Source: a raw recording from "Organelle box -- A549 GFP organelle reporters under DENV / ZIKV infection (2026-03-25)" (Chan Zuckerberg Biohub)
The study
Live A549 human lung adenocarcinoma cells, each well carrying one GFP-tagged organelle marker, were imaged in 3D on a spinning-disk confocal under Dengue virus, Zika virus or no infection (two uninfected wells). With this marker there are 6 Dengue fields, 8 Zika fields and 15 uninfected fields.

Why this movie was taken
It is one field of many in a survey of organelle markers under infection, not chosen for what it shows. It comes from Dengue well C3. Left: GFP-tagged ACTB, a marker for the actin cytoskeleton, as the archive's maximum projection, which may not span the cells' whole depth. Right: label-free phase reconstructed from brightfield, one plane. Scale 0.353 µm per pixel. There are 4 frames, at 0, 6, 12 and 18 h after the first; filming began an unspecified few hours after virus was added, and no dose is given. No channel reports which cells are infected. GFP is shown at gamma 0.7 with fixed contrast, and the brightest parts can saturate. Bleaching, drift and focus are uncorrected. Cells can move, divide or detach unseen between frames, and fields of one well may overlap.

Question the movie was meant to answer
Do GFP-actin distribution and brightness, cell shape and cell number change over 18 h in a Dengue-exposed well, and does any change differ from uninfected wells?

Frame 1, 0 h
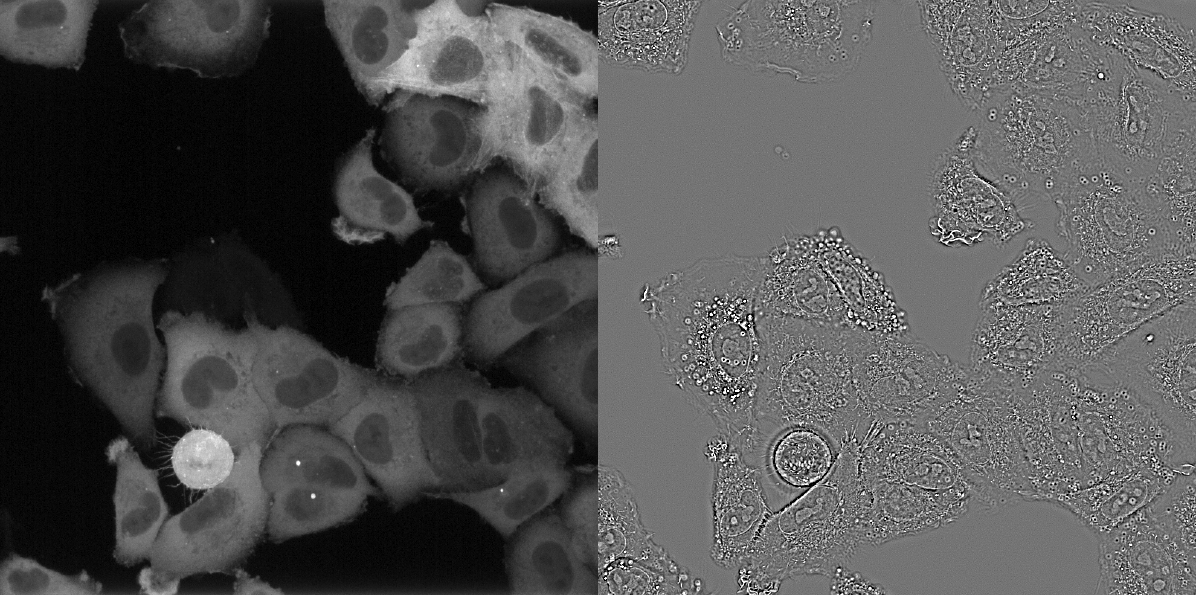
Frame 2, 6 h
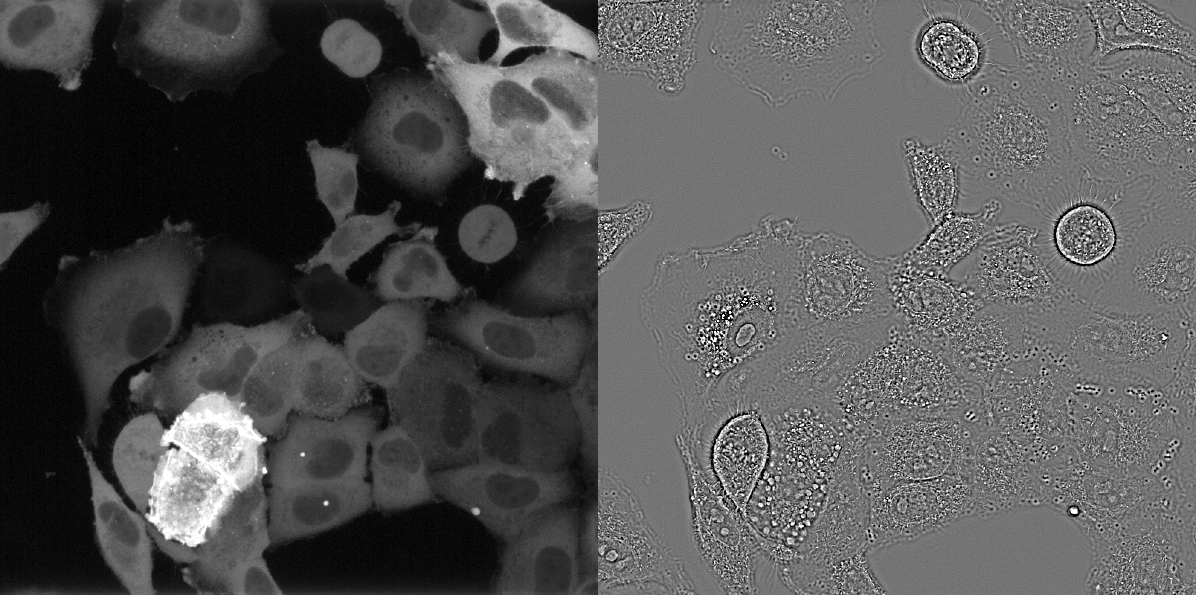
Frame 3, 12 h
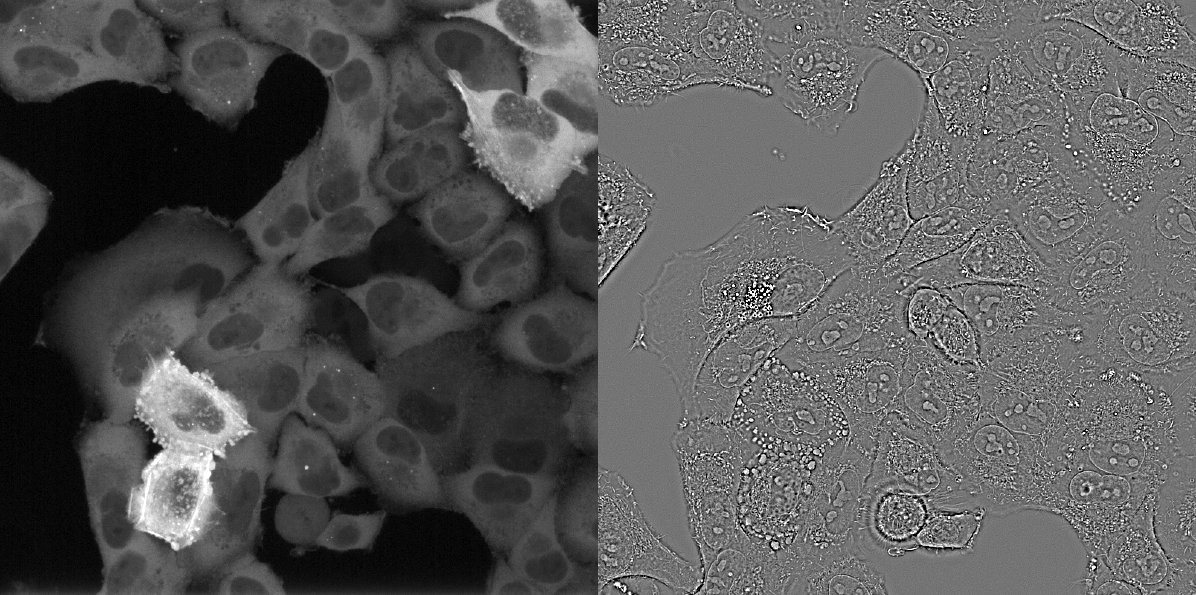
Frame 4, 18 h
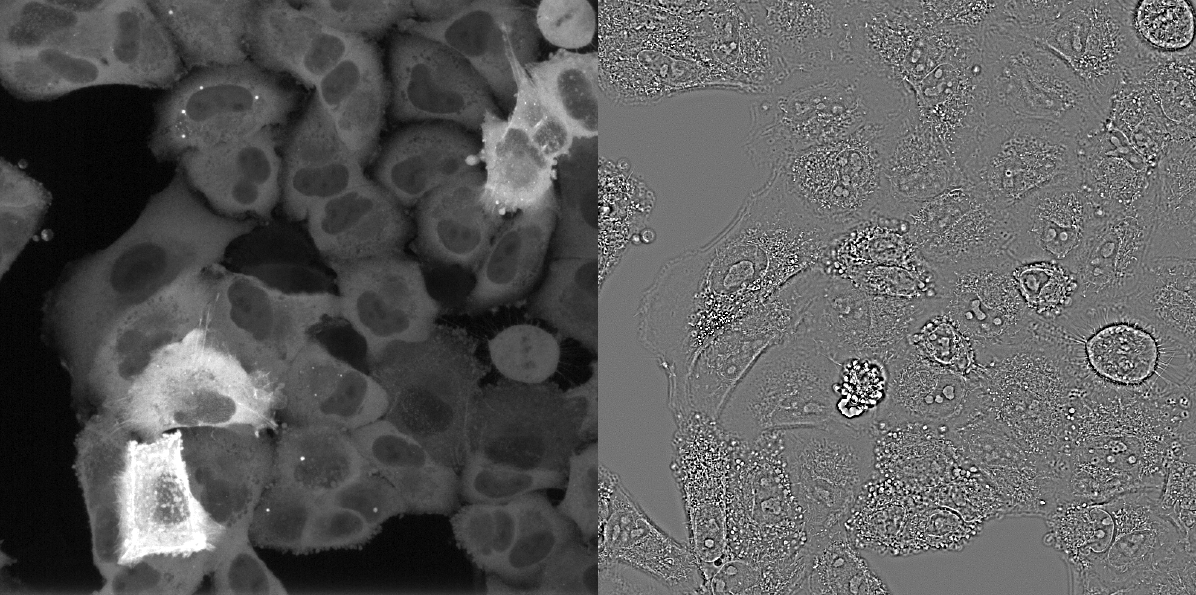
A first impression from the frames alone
Two probable sisters become very actin-bright, knobby and straight-edged, then take different shapes. The frames show one bright sphere with a metaphase-like plate at 0 h. At 6 h two brighter, spread cells share a straight actin-rich border at the same spot. Both are knobby with straight peripheral bundles at 12 h. At 18 h one is a fan with a broad lamella and an actin-lined concave rear, while the other stays box-shaped and knobby, with puncta over its nucleus. A cell that flattens after mitosis would be expected to regain neighbour-like texture within a few hours, so 12 h or more of knobs and bundles is unusual. I infer a persistent high-tension or high-filament cortical state, perhaps driven by excess GFP-ACTB or stress, which one sister leaves by polarising. The fan may instead be escaping its neighbours. Their kinship is inferred across a 6 h gap.

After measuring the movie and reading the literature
Bright actin-tagged cell pair diverges in shape
Two cells carrying unusually much fluorescent actin, probably daughters of one dividing cell, were both knobby with thick actin cables at 6 and 12 hours; by 18 hours one had become a smoother fan of the same brightness, and an even brighter knobby cell in an uninfected well suggests the look does not need the virus.

What this movie cannot tell comes first: it has no infection marker, phalloidin, myosin or force readout, and six unfilmed hours separate frames. Dengue as cause, 'high tension', filament content and kinship are untested. The case is one probable pair in one field.

The first reader describes the cells correctly. At 0 h a rounded, tethered cell about three times brighter than sampled neighbours lies in the lower-left island; at 6 h two very bright abutting cells occupy its place. No other large bright cell lay within 250 pixels, so they are probably its daughters. At 12 h, 2 of 2 are knobby with straight bundles and puncta over the nucleus, and the upper is almost unsaturated. At 18 h it is a fan, while its partner is still boxy and knobby.

I repeated the key comparison with the nucleus excluded. The upper cell's cytoplasm kept its projected brightness (653 to 654) and lost about a third of its fine contrast, less than my first figure. Texture over the nucleus fell from 39 to 11. Two results go against a clean story: the box's cytoplasmic contrast also fell (0.112 to 0.083, partly saturated), and slight blur could mimic the fan's cytoplasmic loss. Neighbours did not lose contrast at 18 h, so a field-wide focus shift is unlikely, but a projection that missed the fan's top surface could still remove some puncta. It would not produce the change of shape.

Virus need not be invoked: uninfected UN1_1 has one brighter, knobby, straight-sided cell at 0 and 6 h. It is clipped and saturated, so this is a resemblance, not a measured match, and no uninfected diverging pair was found in 3 uninfected movies.

Marker level alone does not fit either. In 6 of 6 uninfected bright cell-frames, from at least three cells in one well, cytoplasm was as bright as the 12 h pair or brighter, yet texture over the nucleus was lower (24-33 against 39-62). Cytoplasmic contrast and edge roughness did not separate the groups. A bright mitotic cell in UN1_2 was followed by bright cells with only mild edge bumps (by eye).

The nearest paper opened, PMC3151273, shows that fluorescent actin thickens stress fibres; PMC4769141 shows that actin-GFP stiffens cells; PMC2930870 shows dengue-associated actin rearrangement in another cell type. What remains new is this single divergence at equal brightness. No source paper exists in the record.

Verdict: real appearance, modest interest. That sisters in culture take different shapes is ordinary (established knowledge). Dense filming of bright mitotic cells in uninfected wells, with phalloidin, is the deciding test.

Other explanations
Expression alone: 15%. For: the brightest uninfected cell is knobby. Against: 6 of 6 measured bright uninfected cell-frames are less textured over the nucleus; fan smooth at equal brightness.
Dengue-driven change: 12%. For: the pair is in a dengue well, the second bright clone of this field has bundles, and no dengue-free cell with the full measurable set (bundles, knobs, puncta) was found; dengue rearranges F-actin in ECV304 cells. Against: knobby uninfected cells, ordinary dim neighbours; infection of these cells is unknown.
Slow re-spreading after mitosis: 8%. For: texture is shared by both probable daughters. Against: the box persists to 18 h. My earlier support from the upper-right cell becoming knobby between 6 and 12 h is by eye only; measured change was small (0.061 to 0.072; nuclear 18.5 to 20.5), so I drop it.
Focus, projection or saturation: 5% for the whole. For: blurring the 12 h cell by 1.5 px reproduces the fan's cytoplasmic contrast (0.091 to 0.068). Against: neighbour contrast did not fall at 18 h (0.099 to 0.106), and shape and bundles changed.
Unrelated cells that moved in: about 15%, kinship only.

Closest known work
PMC3151273 (opened by passages), the nearest: EYFP-actin gives pronounced stress-fibre bundles compared with phalloidin-stained untransfected fibroblasts. Same: bundles in fluorescent-actin expressers. Differs: rat fibroblasts, transient expression; the passages read mention no knobs, sisters or spontaneous reversal.
PMC4769141 (opened by passages): actin-GFP raises cell modulus and reduces blebbing in human stem cells. Differs: aspiration mechanics, no lineage.
PMC2930870 (opened by passages): dengue rearranges F-actin in ECV304 cells. Differs: cell type, phalloidin, no link to marker level or sisters.
PMC10766649 and PMC7088618 (search abstracts only): flavivirus cytoskeleton reorganisation. PMC5702049 (abstract only): separation of sisters in intestinal organoids.
Left as new: only the single case of a probable pair sharing, then one losing, this look at equal marker brightness.

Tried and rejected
Whole-object contrast, whole-cell relSD and ridge strength, nucleus-free cytoplasmic contrast and edge roughness: none separates knobby from smooth bright cells. First nuclear ROIs: 'UN f4 b' straddled the nuclear edge, 'UN knobby f3' missed the nucleus, the fan's reference ring took in dark background; replaced by jittered discs. In a check overlap was also seen (UN1_2 f3 c 0.069, ZIKV_3 0.069). First pair split failed at 12 h and was redone. The claim that the fan's contrast halved was withdrawn, as was the upper-right clone as evidence of a measured switch. Projected totals (sphere 1.6, pair 8.8) cannot test inheritance. Segmentation lines, thresholds and ROIs were hand-set and unblinded; some thresholds failed in a check. Not available: raw stacks, dense tracking, infection or phalloidin readout.

